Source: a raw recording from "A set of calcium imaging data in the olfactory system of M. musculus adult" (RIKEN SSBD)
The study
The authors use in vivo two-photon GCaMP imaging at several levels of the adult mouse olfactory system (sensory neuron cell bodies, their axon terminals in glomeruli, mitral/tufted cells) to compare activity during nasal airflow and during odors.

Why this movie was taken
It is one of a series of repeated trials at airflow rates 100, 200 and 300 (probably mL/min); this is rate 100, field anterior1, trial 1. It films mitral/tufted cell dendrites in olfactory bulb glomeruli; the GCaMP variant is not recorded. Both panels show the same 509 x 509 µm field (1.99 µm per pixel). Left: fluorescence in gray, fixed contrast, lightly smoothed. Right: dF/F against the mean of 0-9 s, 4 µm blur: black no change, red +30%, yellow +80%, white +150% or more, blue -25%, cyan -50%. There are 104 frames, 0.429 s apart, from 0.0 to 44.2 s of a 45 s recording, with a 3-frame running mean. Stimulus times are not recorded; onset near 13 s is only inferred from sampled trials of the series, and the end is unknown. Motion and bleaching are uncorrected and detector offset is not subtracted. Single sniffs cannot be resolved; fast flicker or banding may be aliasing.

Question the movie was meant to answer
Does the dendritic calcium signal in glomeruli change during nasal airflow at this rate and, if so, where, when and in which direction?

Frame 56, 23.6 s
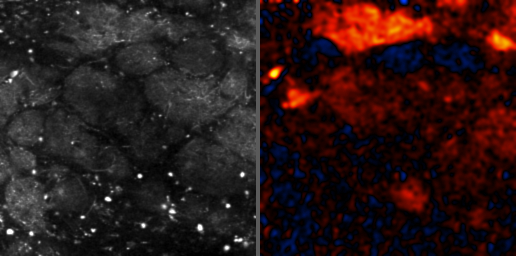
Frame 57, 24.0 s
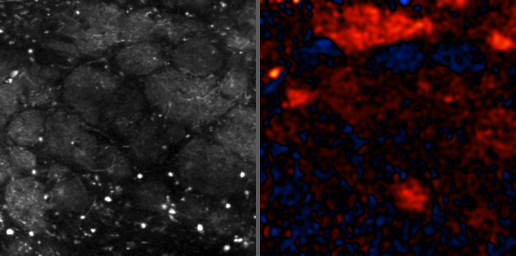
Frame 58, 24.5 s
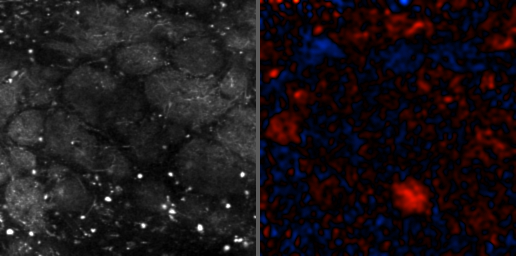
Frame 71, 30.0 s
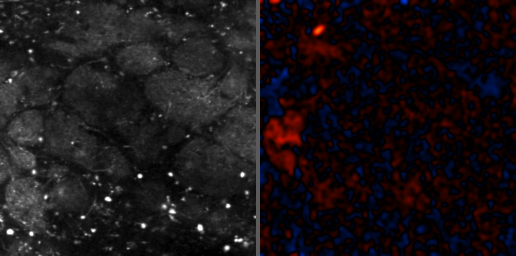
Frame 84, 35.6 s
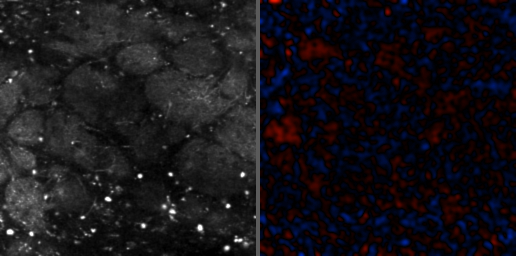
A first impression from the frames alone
A tuft skipped by the main volley switches on when the others switch off, and stays on for about 15 s. Seen: this tuft stays a dark gap (about 10-13%) at 13.7-15.0 s while its neighbours at least double. Its calcium fills the tuft only at 24.5 s, in the same step in which the uppermost tuft collapses. It holds near 15-19% to about 32.6 s and fades by about 40 s. Summary: the late rise recurs in sister trials. Known: bulb output neurons can show off responses, and lateral inhibition can mask sensory drive. Inference: the tuft is either released from inhibition imposed by driven glomeruli, or excited by flow ending (rebound firing, pressure release, changed breathing). The off phase exceeds the on phase and outlasts the stimulus-period response of most tufts, which suggests a glomerulus that signals flow withdrawal.

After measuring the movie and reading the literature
One glomerulus lights up as nasal airflow ends
In one mouse's smell centre, a round cluster of output-neuron dendrites stays almost silent while air is blown through the nose and its neighbours fire, then becomes active for several to fifteen seconds around the time the neighbours switch off, in all six trials examined, though what triggers it is untested.

Glomeruli are the round tangles where nasal sensory axons meet the dendrites of mitral and tufted cells. The test that would settle this finding, changing how long the air flows while recording breathing, cannot be run on these files: all six trials have the same flow timing. Offset as the cause is therefore inferred.

What is seen is solid, for one tuft in one animal. Airflow excites nearly every tuft from about 13.3 s, and most fall silent near 24 s. One tuft at the left edge rises by only 14% during the first volley, while its neighbour triples, and even that is probably scattered light: the dim ring around it gains almost three times as much absolute fluorescence. It then sits near baseline, and rises late in 6 of 6 trials. The late signal fills the tuft and all four quadrants while most of the field returns to zero; image shifts, bleaching and saturation do not explain it, and a 3-frame average cannot create a rise lasting many seconds.

Timing is less tidy than the first reading said. The steepest rise falls within 0.2 s of the top tuft's collapse in 4 of 6 trials. In the other two it comes 1.6 and 2.5 s later, and one of these has no step at the collapse. At rate 100 the mean already creeps up from about 22 s. Duration also varies: it drops below half its peak between 29.6 and 35.6 s. The response is 54% at rate 300, against 20-27% at 100 and 200, but that is a single trial. Nor is the tuft alone: a lower-right tuft rises late too, weakly at rate 100.

The best explanation is an OFF-type response linked to the end of airflow, about 0.65 likely. Why is open. Release from inhibition is possible, but the tuft shows little suppression during flow and goes on rising seconds after its neighbours are silent. Changed breathing or pressure when flow stops fits as well; an earlier study saw apparent offset responses when sniff bursts occurred. A slow response timed from flow onset is not excluded.

The nearest known result is PMC3578271, where 2% of responding glomerular regions had OFF responses to odor, proven with varied durations. Mitral off responses and decrement-preferring cells are also known. What may be new is only the stimulus, airflow, and the long duration. The likely source paper, Iwata et al. 2017, could not be read, so absence from print is not established. This is a reproducible new case of a known kind.

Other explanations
1. Slow excitation at a fixed delay from flow onset, about 0.25. For: creep before the collapse, no step in 100_4, identical flow timing in all trials. Against: steepest rise within 0.2 s of the collapse in 4 of 6.
2. Sensory drive at flow end (pressure release, changed breathing or flow direction, odor carry-over), about 0.35. For: lasts many seconds, continues to grow after the collapse, largest after rate 300; PMC3610170 reports apparent odor-offset responses when sniff bursts occurred. Against: most tufts do not respond. No breathing trace to test it.
3. Release from lateral inhibition or rebound, about 0.3. For: another tuft (upper left) falls to -14 to -20% during flow at rate 100. Against: the tuft itself shows little suppression (raw -3 to +6%; -0.4 to -4.8% after an assumed scatter correction), and the rise outlasts the collapse by 4-5 s.
4. Motion, focus, bleaching, scatter, or processing, about 0.05. Against: local, outline-filling, sub-pixel shifts, neighbours near zero, 6 of 6. At rate 300 texture correlation drops to 0.977 overall and 0.873 inside the tuft, which a changing calcium pattern also predicts.
5. Spontaneous activity, about 0.05. Against: baseline maxima 4.0-8.2% versus peaks 25-64% at the same epoch. It may explain the early creep and the trial-to-trial jitter.

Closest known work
NEAREST: PMC3578271 (opened). Same: two-photon calcium OFF responses at stimulus end in mouse bulb, in 3% of responding cells and 2% of 91 responding glomerular regions; varied duration proved offset rather than delay; 4 of 7 inhibited cells rebounded. Differs: 2 s odor pulses, bulk dye, juxtaglomerular cells. Left as new: a possible OFF response to nasal airflow itself, in mitral/tufted dendrites, lasting many seconds, without the duration control that paper had.
PMC4219419 (opened): mitral cells occasionally show off responses to odor, external tufted cells none; cites Davison and Katz 2007 and Kato 2012 (neither opened). Differs: odor, cell bodies.
PMC6397952 (opened): a subset of mitral/tufted cells prefers concentration decrements, scaling with step size. Differs: constant total airflow, spikes.
PMC3610170 (opened): M/T glomerular imaging; odor offset gives apparent responses if sniff bursts occur. The main warning here.
PMC8059884 (opened in part): suppression of M/T calcium nearly always accompanies reduced glutamate input; weakens the release-from-lateral-inhibition reading.
PMC13116878 (opened in part): airflow-evoked glomerular activity; no offset response in the passages read.
PMC3027679 (abstract only): nasal flow rate reshapes rat bulb odor responses.

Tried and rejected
Motion or focus (shifts 0.3 px or less in the trials whose printed range was visible), bleaching, saturation: rejected as causes. Strict simultaneity with the collapse: rejected for 2 of 6 trials and for the rate-100 mean. A genuine volley response: not supported once the surround is measured. The first scatter correction (0.7 x ring) made the tuft look strongly suppressed, but that fraction was arbitrary, so no suppression is claimed. Flow-graded amplitude as a firm claim: dropped, it rests on one trial.
Processing: the 3-frame running mean can shift or smear onset by only 0.43 s, so it cannot make a rise of many seconds, nor the 0.75-1.97 s lead in three trials. The dF/F display divides by a 0-9 s mean, but the rise was re-measured from the gray panel. The movies hold 8-bit, lightly smoothed gray with the detector offset left in, so percentages are approximate. The single optical plane cannot exclude light from tissue above or below, although the dark ring gains only 3-7 (x0.001) against 32-88 in the tuft in the late phase. The recording stops at 44.2 s, with the tuft at 15-16% at rate 300, so full decay there is unseen. First script failed.

